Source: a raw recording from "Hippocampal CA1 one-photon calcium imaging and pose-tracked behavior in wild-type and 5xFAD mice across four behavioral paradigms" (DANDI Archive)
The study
A collection of 201 sessions from 47 mice, made for asking how CA1 cells represent place, movement, objects and context across days, genotypes and drug treatments.

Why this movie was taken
It is one open-field recording of many, not chosen for what it shows. Wild-type female F31, 12 months old, freely explored a round 98 cm arena on day 2 of 3, after MK-801 (NMDA-receptor blocker, 0.3 mg/kg i.p.). The clip starts 582 s into the session, about 11 min after injection, and lasts 59.43 s (178 frames, about 0.34 s apart, each averaging 10). A head-mounted miniscope views dorsal CA1 through a GRIN lens; GCaMP6s brightens as calcium rises in active neurons. Left: fluorescence, fixed contrast. Right: local rise above each pixel's 30th percentile, diffuse background removed, black 0 to white +30.2%; field-wide changes show only on the left. Pixels 2.15 µm. The authors corrected motion; bleaching is uncorrected. Averaging hides fast onsets, and compression leaves blocky texture. The mouse is not shown; scoring puts it by the wall throughout, speed 1-16 cm/s (2 s means), about 1 from 44 s, with auto-scored rearing in many bouts, the last 42.4-59.4 s.

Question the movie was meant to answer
Which CA1 cells are active, when, and does activity vary with the mouse's behaviour under MK-801?

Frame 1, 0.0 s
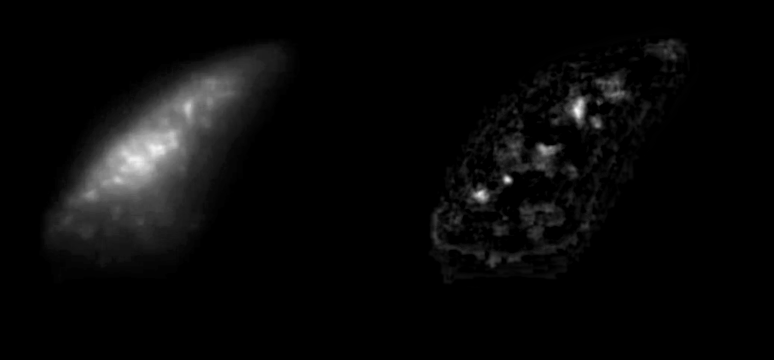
Dorsal CA1 is seen here through its layer of tightly packed pyramidal cells, which fire when CA3 and entorhinal excitation overcomes inhibition from local interneurons. Spikes open voltage-gated calcium channels, and GCaMP6s reports the calcium entry with a decay lasting around a second or more, so a bright cell may have fired shortly before the frame. The CAG promoter driving the sensor is not restricted to pyramidal cells, so a given source is probably, not certainly, one. In other work, many of these cells fire at particular places, making only a sparse subset active at once. MK-801 blocks open NMDA-receptor channels on both pyramidal cells and interneurons, so it could weaken excitation or release cells from inhibition. This clip asks which cells still fire, and whether they follow movement, pausing and rearing.

Activity is sparse now: about four or five sites stand well above their own baseline while most of the tissue stays near it. One compact source, about 16 µm across at half its peak, is the size of a single soma with slight blur; a larger elongated one, roughly 50 µm long and 25 µm wide, probably combines neighbouring cells. Fainter, broader patches may be out-of-focus cells or neuropil. The brightest band of raw fluorescence largely lacks matching local rises, so it mainly reflects dense labelling and resting signal. One frame cannot separate a drug effect from normal sparse firing.

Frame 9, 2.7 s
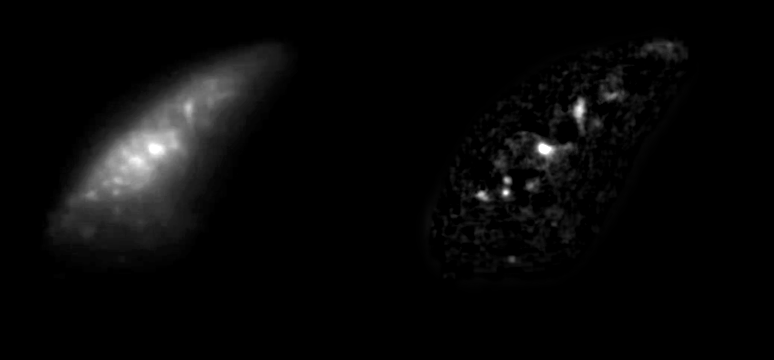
A new pair of CA1 cells has fired while earlier ones wind down, so the active set is turning over within seconds. The central source, moderately raised at first, begins climbing by 1.7 s and is intense by 2.0 s, now standing out even in raw fluorescence. A rise spread over two or three frames fits a burst or train of spikes whose calcium adds up, though slow GCaMP6s kinetics contribute. A second compact source, absent at 1.7 s, appears at 2.0 s and strengthens to 2.7 s, about 25 µm from the small soma already active. That soma stays visible as it dims, so this is probably a neighbouring cell.

The elongated source strengthens until about 1.3 s, then fades slightly, consistent with calcium clearance after firing slows. The two new signals arise roughly 125 µm apart and within about a frame of each other, through shared input or coincidence. The broad patches noted earlier faded along with the rim of the field, so a change in diffuse background may have contributed. Spiking clearly persists under MK-801, but two onsets cannot link it to behaviour.

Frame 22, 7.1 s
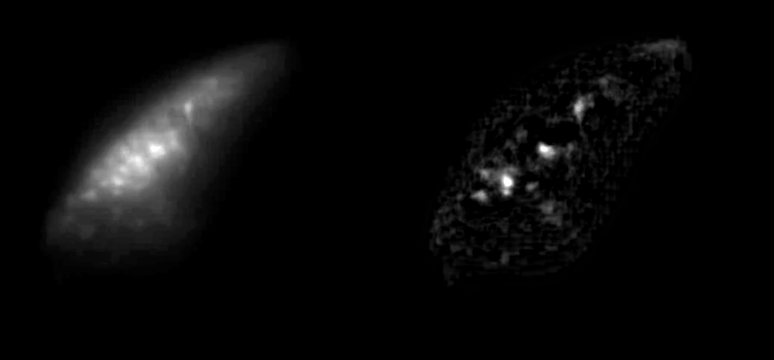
The balance of firing shifts between neighbouring CA1 cells rather than across the whole field. In the close pair, the soma that was dimming at 2.7 s climbs again from about 4.0 s, overtakes its newer partner by 4.7 s and is the stronger of the two by 7.1 s, while that partner gradually fades. Opposite time courses only about 25 µm apart support two separate cells, not one cell or shared movement. The stepwise rise probably reflects renewed spiking adding calcium before the last load clears. Faint haze around it may be neuropil or deeper cells.

The central cell stays at the display ceiling until about 4.7 s, then its bright core shrinks slowly, while raw fluorescence at the site, itself near the display limit, barely falls. Such persistence suggests spikes continued past its onset, although the clipped peak hides when firing slowed. A side lobe appears beside the elongated source by 4.0 s and strengthens by 5.4 s, also in raw fluorescence, supporting the view that several cells contribute there. These cells can thus sustain or renew activity under MK-801, but nothing here identifies a behavioural trigger.

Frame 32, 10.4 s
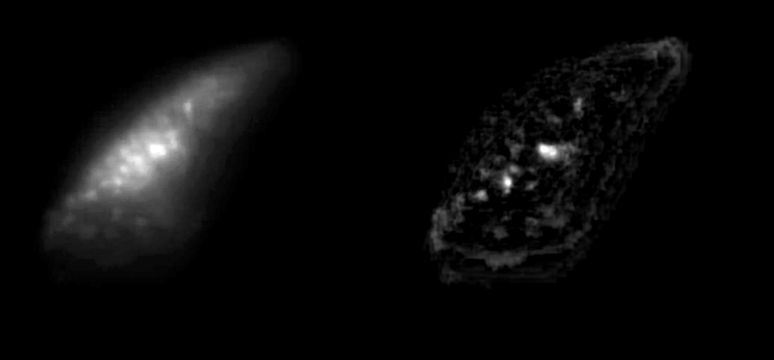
Activity strengthens again in the central CA1 cell group while the soma that led at 7.1 s begins to decline. The central source, which had shrunk to about 8 s, broadens from 8.7 s. Its faint shoulder has become a second lobe about 20 µm from the first peak. That spacing fits a neighbouring pyramidal cell now firing beside the original one, perhaps with renewed spikes in both, though one blurred cell plus neuropil could look similar.

The broadening starts as diffuse raw fluorescence climbs across the field, by about 7% from 8.1 to 10.4 s, and the rim lights up with it. The tissue does not move sideways, so this is a change in focus, out-of-focus cells or neuropil, as the mouse moves faster (8 cm/s over 8–10 s). The rim and the faint patches near it are therefore weak evidence of firing.

The other soma holds until about 8.4 s, then its core shrinks over roughly two seconds, though it is still strong at 10.4 s, as expected when spiking slows and calcium is cleared. The elongated source also keeps fading. Cell-sized activity stays sparse and local under MK-801, with no sign of cells recruited together.

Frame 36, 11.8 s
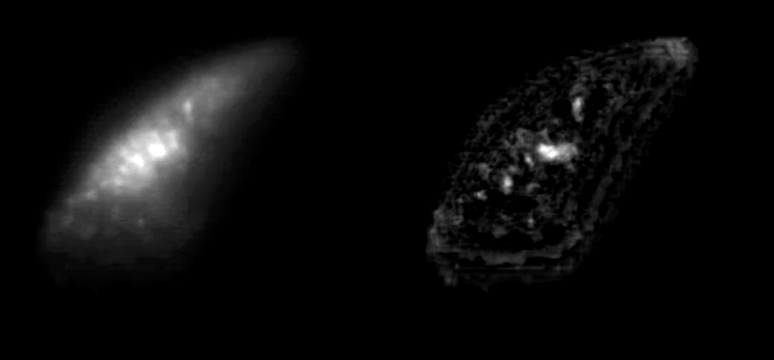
Activity is spreading locally from the central CA1 group, where a third site now probably contributes, as the mouse makes its fastest run of the clip. Tissue next to the two earlier lobes, only weakly raised at 10.4 s, strengthens by 11.1 s and keeps brightening to 11.8 s, strongest about 40 µm from the main peak and extending to about 60 µm. That is too far for one soma, so one or more neighbouring pyramidal cells have probably begun firing, although its diffuse outline also fits neuropil or deeper cells. The main peak stays high, suggesting recent or continuing spikes.

Farther along the cell band, the elongated source brightens again by 11.8 s, also in raw fluorescence, consistent with calcium from new spikes. Its peak lies about 15 µm from where it was at the start, a further sign of several cells there. Meanwhile, the soma that led at 7.1 s keeps dimming.

Diffuse raw fluorescence and the rim keep rising while the mouse averages 16 cm/s over 10–12 s and rearing is scored from 11.1 s. Neuropil and deeper cells could be more active during running, but focus could also change with movement. Two small sites that emerge then remain uncertain.

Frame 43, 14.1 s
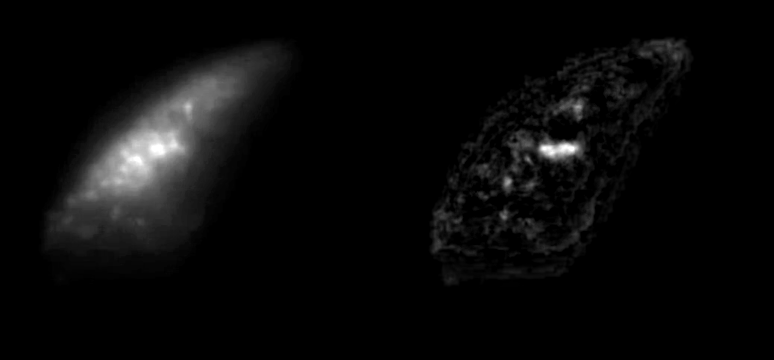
The cells next to the central CA1 peak have now fired strongly enough to match it, strengthening the earlier case for recruitment beside the first group. Their signal changes little until about 12.8 s, climbs sharply by 13.4 s, and stays high through 14.1 s, also brightening in raw fluorescence. The diffuse patch has sharpened into a distinct peak about 50 µm from the middle of the first pair, which favours one or more pyramidal somata over neuropil alone. A fresh burst adding calcium would explain this step. The main peak stays high, probably through continued or renewed spiking.

Farther along the band, the elongated source weakens by about 13.8 s, consistent with firing slowing and calcium clearing. The soma that led at 7.1 s fades only slowly. Neighbours thus stay active together under MK-801 while more distant cells quieten, but shared input remains a guess.

The diffuse signal peaks at 12.4 s, roughly 15% above its level before the run, then drops within a frame or two at 13.4–13.8 s as the mouse slows and the scored rearing bout ends at 14.0 s. That timing fits lower neuropil activity or a return of focus, and may explain why the elongated source looks more diffuse.

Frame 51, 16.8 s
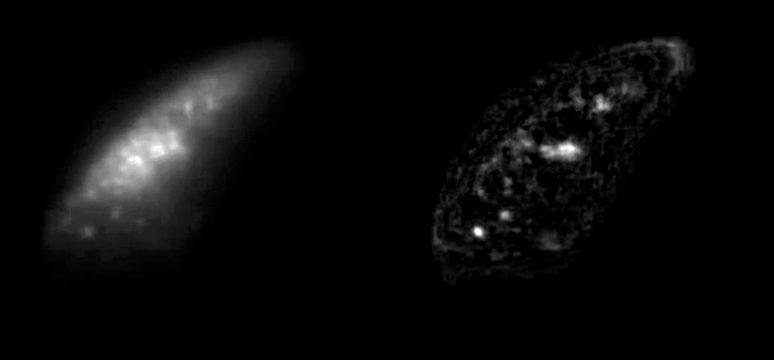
CA1 firing is moving to new cells while the central group partly winds down. A compact soma near the sparsely labelled end of the field is absent at 15.8 s, clear by 16.5 s and stronger at 16.8 s. It also stands out in raw fluorescence, so it has probably just fired a burst. About 65 µm away, a soma that was faint at 14.1 s brightens to a maximum around 15.1–15.4 s, then dims a little, as expected when spiking slows and calcium is cleared.

At the opposite end of the cell band, roughly 375 µm from the new soma, another source emerges at 15.8 s and is strong by 16.5 s. Its compact rise in raw fluorescence, while the diffuse background is not rising, favours firing over a change of focus. Near-simultaneous onset so far apart could be coincidence or shared input.

In the central group, one peak fades while its neighbour stays bright, further evidence for separate cells. Activity remains sparse under MK-801. The mouse is slow (1 cm/s over 16–18 s) and the two distant onsets fall at the end of a scored rearing bout (15.2–16.4 s), but one coincidence cannot show a trigger.

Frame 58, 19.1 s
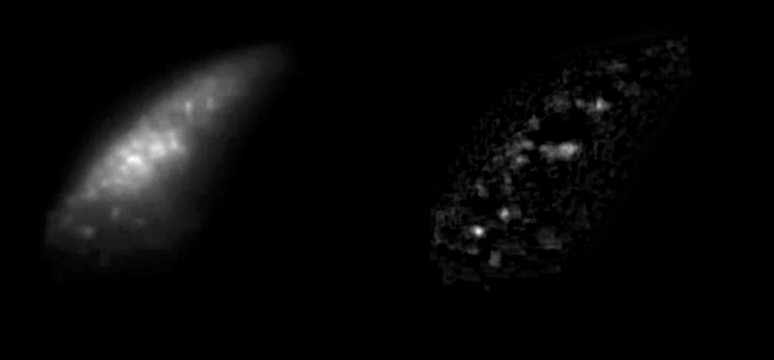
CA1 is in a quieter phase: cells that fired earlier are clearing calcium and no strong new source joins them. The central group dims gradually from 16.8 to 19.1 s, and both its lobes remain visible. A decline this slow suggests spiking has tapered off rather than stopped at once, with GCaMP6s kinetics prolonging it. The source recruited at the far end of the band shrinks and fades too. Its decay is steeper than the background's, supporting local firing, although the rim and diffuse signal also fall.

The new soma at the sparsely labelled end stays bright until about 18.1 s, then dims, consistent with a burst ending. Its neighbour about 65 µm away, already fading after its 15 s peak, brightens modestly around 18.1–18.5 s before weakening, probably through a few renewed spikes.

The blocky patch near the lower edge is too angular to count as a cell. Rearing is scored for most of this interval, as it was in some busier ones, so this lull could be normal sparse firing; neither MK-801 nor behaviour can be identified as its cause.

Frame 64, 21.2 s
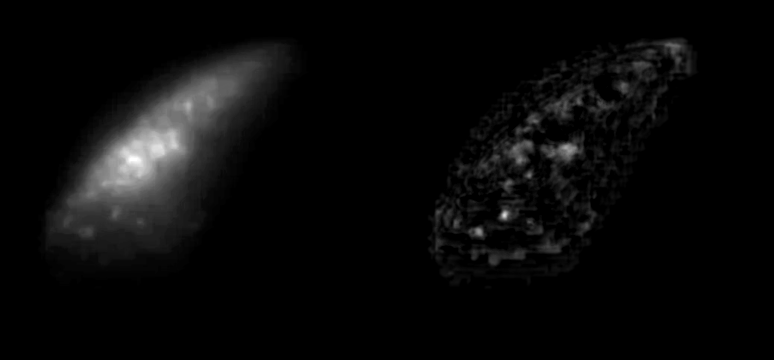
CA1 stays in its lull, with activity passing between the two somata at the sparsely labelled end. The one that burst around 16.8 s dims steadily, faster after about 19.8 s. Its neighbour about 65 µm away strengthens modestly by 20.8 s and is the brighter of the two at 21.2 s. Opposite trends fit a few renewed spikes in one cell while the other clears calcium, though the modest rise could partly reflect a change of focus.

The central group dims only slightly until 20.8 s, suggesting occasional spikes still top up its calcium. About 115 µm farther along the band, a source fades gradually and is nearly lost at 21.2 s.

Raw fluorescence across the field climbs steadily from about 19.5 s, by roughly 8% at 21.2 s, as the rim lights up and the texture softens. The tissue keeps its place, so a change of focus or a shared rise in neuropil and deeper cells is likelier than sideways movement. The blurrier central group and the hazier patch beside it are therefore weak evidence of new firing. The mouse is moving moderately (5–6 cm/s) with rearing scored until 21.1 s, so no behavioural trigger or MK-801 effect can be identified.

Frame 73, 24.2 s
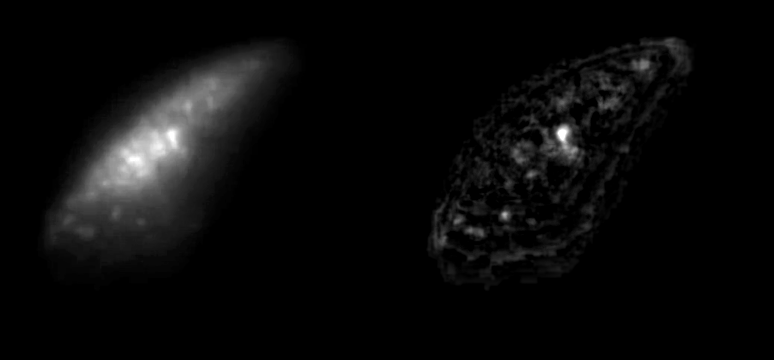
A CA1 cell at the edge of the central group has fired strongly, ending the lull. It does not stand out at 22.8 s, appears at 23.2 s, is strong by 23.5 s and reaches the display ceiling by 24.2 s, also brightening in raw fluorescence. This stepwise rise fits a burst or train of spikes, since nearby tissue shows no comparable rise. It lies about 30 µm from the peak that led this group at 21.2 s, so it is probably a separate pyramidal soma. A tapering bridge between them could be a proximal dendrite, another cell or scattered light.

The group's earlier peak stays dim beside it, and both somata at the sparsely labelled end decline, consistent with calcium clearing. Diffuse raw fluorescence stays raised throughout, peaking near 23.2 s, so the neuropil or focus change that began in the lull persists while the mouse moves at 7–8 cm/s. A small elongated source at the narrow far end also brightens, more than its own surroundings, so some local firing is probable despite the nearby rim. The cell's onset falls between two scored rearing bouts; one burst cannot be tied to behaviour or MK-801.

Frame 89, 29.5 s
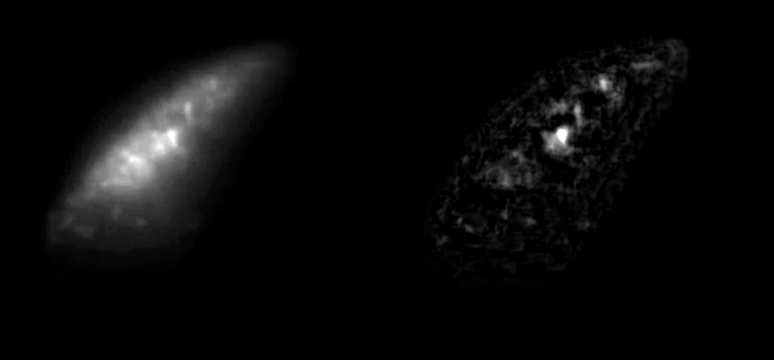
The cell that ended the lull keeps its calcium high, while other cells along the band become active. Its signal stays at the display ceiling from 24.2 to 29.5 s and remains bright in raw fluorescence. Over five seconds is long for one brief burst, so spiking probably continued or recurred, though clipping hides its pattern. Haze along its flank strengthens at 27.9 s and outlasts the earlier tapering bridge, consistent with a neighbouring cell or neuropil. The raw field also brightens then, so focus may contribute.

About 60 µm from it, a patch doubles within a frame at 26.2 s, also in raw fluorescence while the background is falling, and fades over about 1.5 s, fitting a brief burst in a blurred cell. About 140 µm away, a compact source still faint at 27.9 s is clear at 28.5 s and persists at 29.5 s, suggesting a new burst. A narrow source about 60 µm from the central cell emerges by 29.5 s at the site of the elongated source from the start of the clip, so cells there have probably fired again, although the rim and texture change at the same time. The somata at the sparsely labelled end fade, as expected from calcium clearance. Firing stays sparse under MK-801, with no identifiable behavioural trigger.

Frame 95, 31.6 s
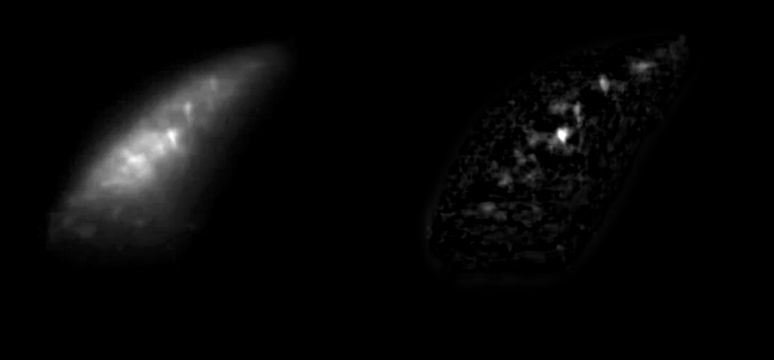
The central CA1 cell is probably winding down, while its neighbours along the band hold most of their calcium. It still reaches the display ceiling at 31.6 s, but its bright core shrinks gradually, halving in area from 29.5 s, consistent with spiking slowing as calcium clears. The haze beneath it dims too, so scattered light or neuropil linked to this cell may contribute.

The narrow source about 60 µm away persists throughout, weakening the earlier suspicion that it came only from a rim and texture change; cells that fired around 29 s are now more likely. The compact soma about 140 µm away also persists, dimmed by about a quarter, as expected after a burst.

Two faint patches, one about 55 µm from the central cell and one at the sparsely labelled end, emerge around 31.2 s. They could be weak firing, but the rim darkens and sources elongate by 31.6 s, so focus may contribute. No strong new recruitment is visible.

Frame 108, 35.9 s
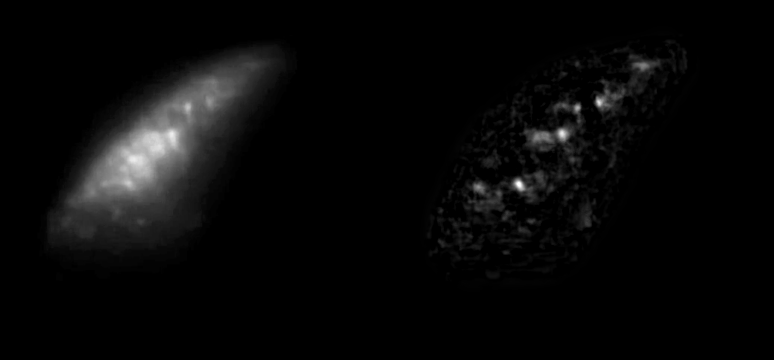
CA1 firing passes between neighbouring cells again. The compact soma about 140 µm from the central cell fades steadily from 32.2 s, while a source about 40 µm from it appears by 34.6 s and is bright by 35.3 s, also in raw fluorescence. One cell's calcium is clearing as a separate neighbour bursts. The new source lies within about 10 µm of the site that fired at 16.5 s, so the same cell may have fired again.

The central cell stays bright until about 34 s, then its core dims sharply to 35.6 s, supporting the earlier reading that it was winding down; a partial recovery at 35.9 s suggests a few more spikes. A diffuse patch about 50 µm beside it strengthens from 33.6 to 34.6 s and persists, probably from blurred or deeper cells, or neuropil. The narrow source brightens around 33 s, fitting renewed spikes, then begins to weaken by 35.9 s.

Toward the sparsely labelled end, a compact soma faintly raised at 35.3 s is strong by 35.9 s, with a fainter site about 90 µm away. The sharp local peak in raw fluorescence favours a new burst. Rearing is scored from 34.3 s, close to the first onset, but earlier bouts began without a comparable burst, so a trigger is not established.

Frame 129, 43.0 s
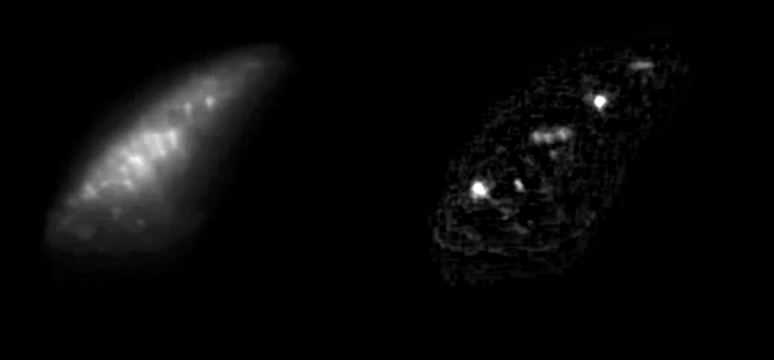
Two CA1 cells roughly 320 µm apart now lead the activity, having risen at different times. The cell that burst near 35.3 s first dims, then climbs again by 38.3 s and stays at the display ceiling from 38.9 to 43.0 s, also brightening in raw fluorescence. Such persistence suggests a spike train or repeated bursts, though clipping hides its pattern.

The faint site doubted at 35.9 s now looks like a real cell: it jumps by 36.3 s, weakens until about 41 s, then surges to the ceiling by 42.3 s, consistent with two bouts of firing. The soma about 90 µm away peaks around 36.3–37.3 s and fades slowly, so its neighbour's surge is not simply a regional change.

The central cell dims in steps, with small recoveries at 36.3 and 41.6 s, while the diffuse patch beside it resolves into lobes, supporting blurred neighbouring somata over neuropil alone. The narrow source is lost by about 42 s. Both leading cells' final climbs (38.3–38.9 s and about 41.6 s) precede the last rearing bout from 42.4 s but fall within or beside earlier bouts at 38.0–38.5 and 38.9–41.8 s. Rearing is scored for most of this interval, so the overlap says little about cause.

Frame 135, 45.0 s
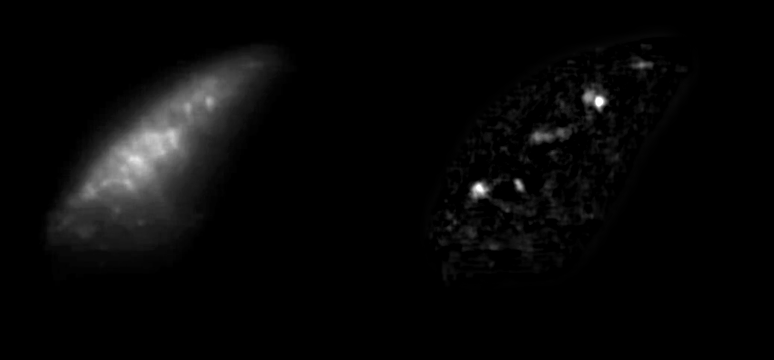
The cells keep changing independently: one leading CA1 cell holds its calcium while the other winds down, and a neighbour of the first probably joins in. The cell that burst near 35.3 s stays at the display ceiling throughout, suggesting continued or repeated spiking. Beside it, about 25 µm away, a broader signal barely visible at 43.0 s grows from 43.6 to about 44.3 s, then persists at 45.0 s. Its slow rise and soft outline fit a deeper or blurred pyramidal cell firing modestly, though neuropil is possible.

About 320 µm away, the cell that surged by 43.0 s shrinks gradually, as expected when spiking slows and calcium clears, while its neighbour about 90 µm away holds. The lobed patch dims unevenly, with the central cell's end fading first, further support for several cells there.

Diffuse raw fluorescence begins to fall just as the mouse nearly stops at 44 s, by about 7% to 45.0 s. That could mean less neuropil and deep-cell activity at rest, or a change of focus. The new signal starts after the last rearing bout begins and before the mouse nearly stops, but one onset cannot establish a link.

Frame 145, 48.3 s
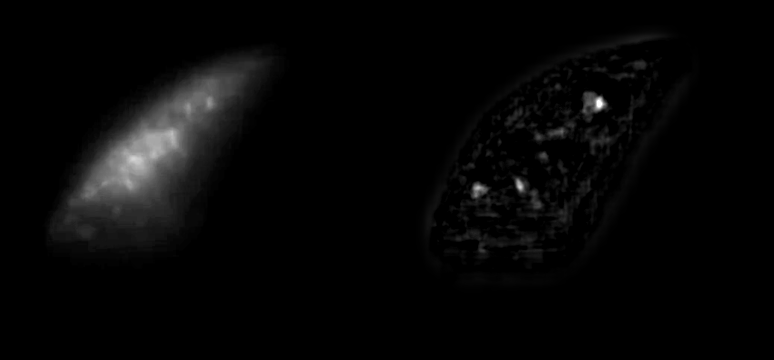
CA1's diffuse signal drops markedly as the mouse stays nearly still, and few new cells are recruited, while one cell keeps its calcium high. Raw fluorescence falls about 10% over the core of the field between 45.0 and 48.3 s and proportionally much more at its margins. A uniform dimming or slow bleaching would not do this, so less neuropil and out-of-focus activity at rest, or a change of focus, is likelier.

The cell that burst near 35.3 s stays at the display ceiling, though its core narrows by 48.3 s; continued spiking probably sustained it and may now be slowing. Its softer neighbour holds to about 47 s, then halves by 48.3 s. About 320 µm away, the cell that surged by 43.0 s fades steadily over three seconds as calcium clears, while the soma about 90 µm from it holds.

The lobed patch loses its brighter end first, leaving the other end stronger around 46.7–47.7 s, which again supports separate cells. About 45 µm from the fading end, a small source emerges at 46.0 s, peaks by 47.3–47.7 s and weakens, fitting a few spikes in a deeper cell. A fainter site about 55 µm from the steady soma is less certain.

Firing is sustained in single cells while the mouse is nearly stationary and scored as rearing, but no group of cells visibly switches on together.

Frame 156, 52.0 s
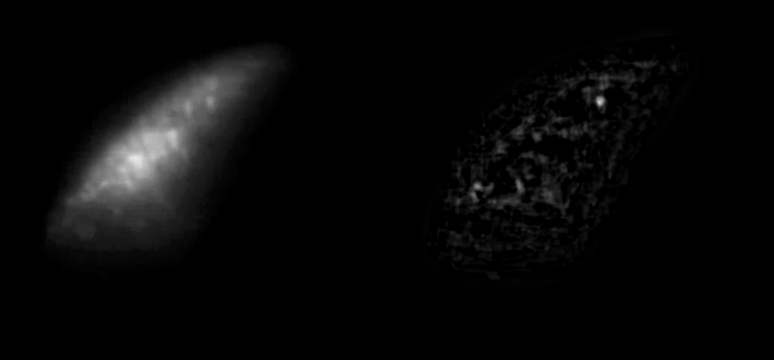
The cell that burst near 35.3 s finally winds down, taking CA1 to one of its quietest states in this clip. After about eleven seconds at the display ceiling, its bright core disappears by about 50 s and it keeps dimming to 52.0 s. It also loses contrast in raw fluorescence against the surrounding tissue, so its spiking has probably slowed and calcium is being cleared. Its softer neighbour fades alongside it; shared loss of drive is possible, but scattered light from the bright cell may contribute.

About 320 µm away, the cell that surged by 43.0 s fades further and then levels off, and the soma about 90 µm from it declines gradually from about 49 s. The lobed patch sinks towards the background. The area of clearly raised, cell-sized signal is now about an eighth of its level before the mouse nearly stopped.

The diffuse raw signal reaches its lowest point near 49 s, then climbs about 17% by 52.0 s without a matching local source, so a change of focus or a diffuse neuropil rise is likelier than new firing of visible cells, and may exaggerate the last fading. Its recovery also rules out bleaching as the sole cause of the earlier drop. Activity falls four to six seconds after the mouse nearly stopped, with no new change in speed or scored rearing; a delayed effect of stopping is possible, but one episode cannot show it.

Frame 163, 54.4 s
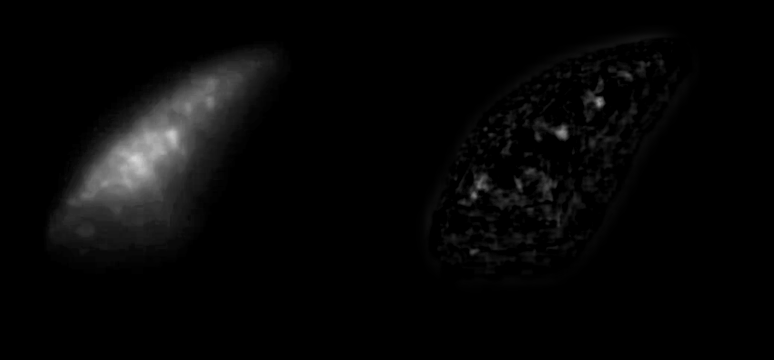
A cell in CA1's central region has just fired, interrupting the quiet phase. Its site shows nothing above baseline through 54.1 s, then a compact source appears at 54.4 s, about 105 µm from the fading cell that burst near 35.3 s. It lies within about 5 µm of the cell that ended the lull at 23.2 s, whose signal had faded to baseline only by about 53 s, so that cell has probably fired again. The same spot brightens in raw fluorescence, so a spike burst is likely, though one frame cannot show whether firing continues. A faint site about 50 µm away was already present and barely changes, so it is probably a separate weak source; the haze between them could be neuropil or scattered light.

The cell that burst near 35.3 s keeps dimming, as expected while calcium clears; its softer neighbour shows no clear change. About 35 µm from that cell, the site active at 28.5 s is weakly raised again by 52.7 s, including in raw fluorescence, fitting a few spikes. The diffuse raw signal falls back by about 9% after 52.4 s, so focus may contribute to faint changes.

The new onset comes during unchanged near-immobility and scored rearing, so it does not mark the start of either state.

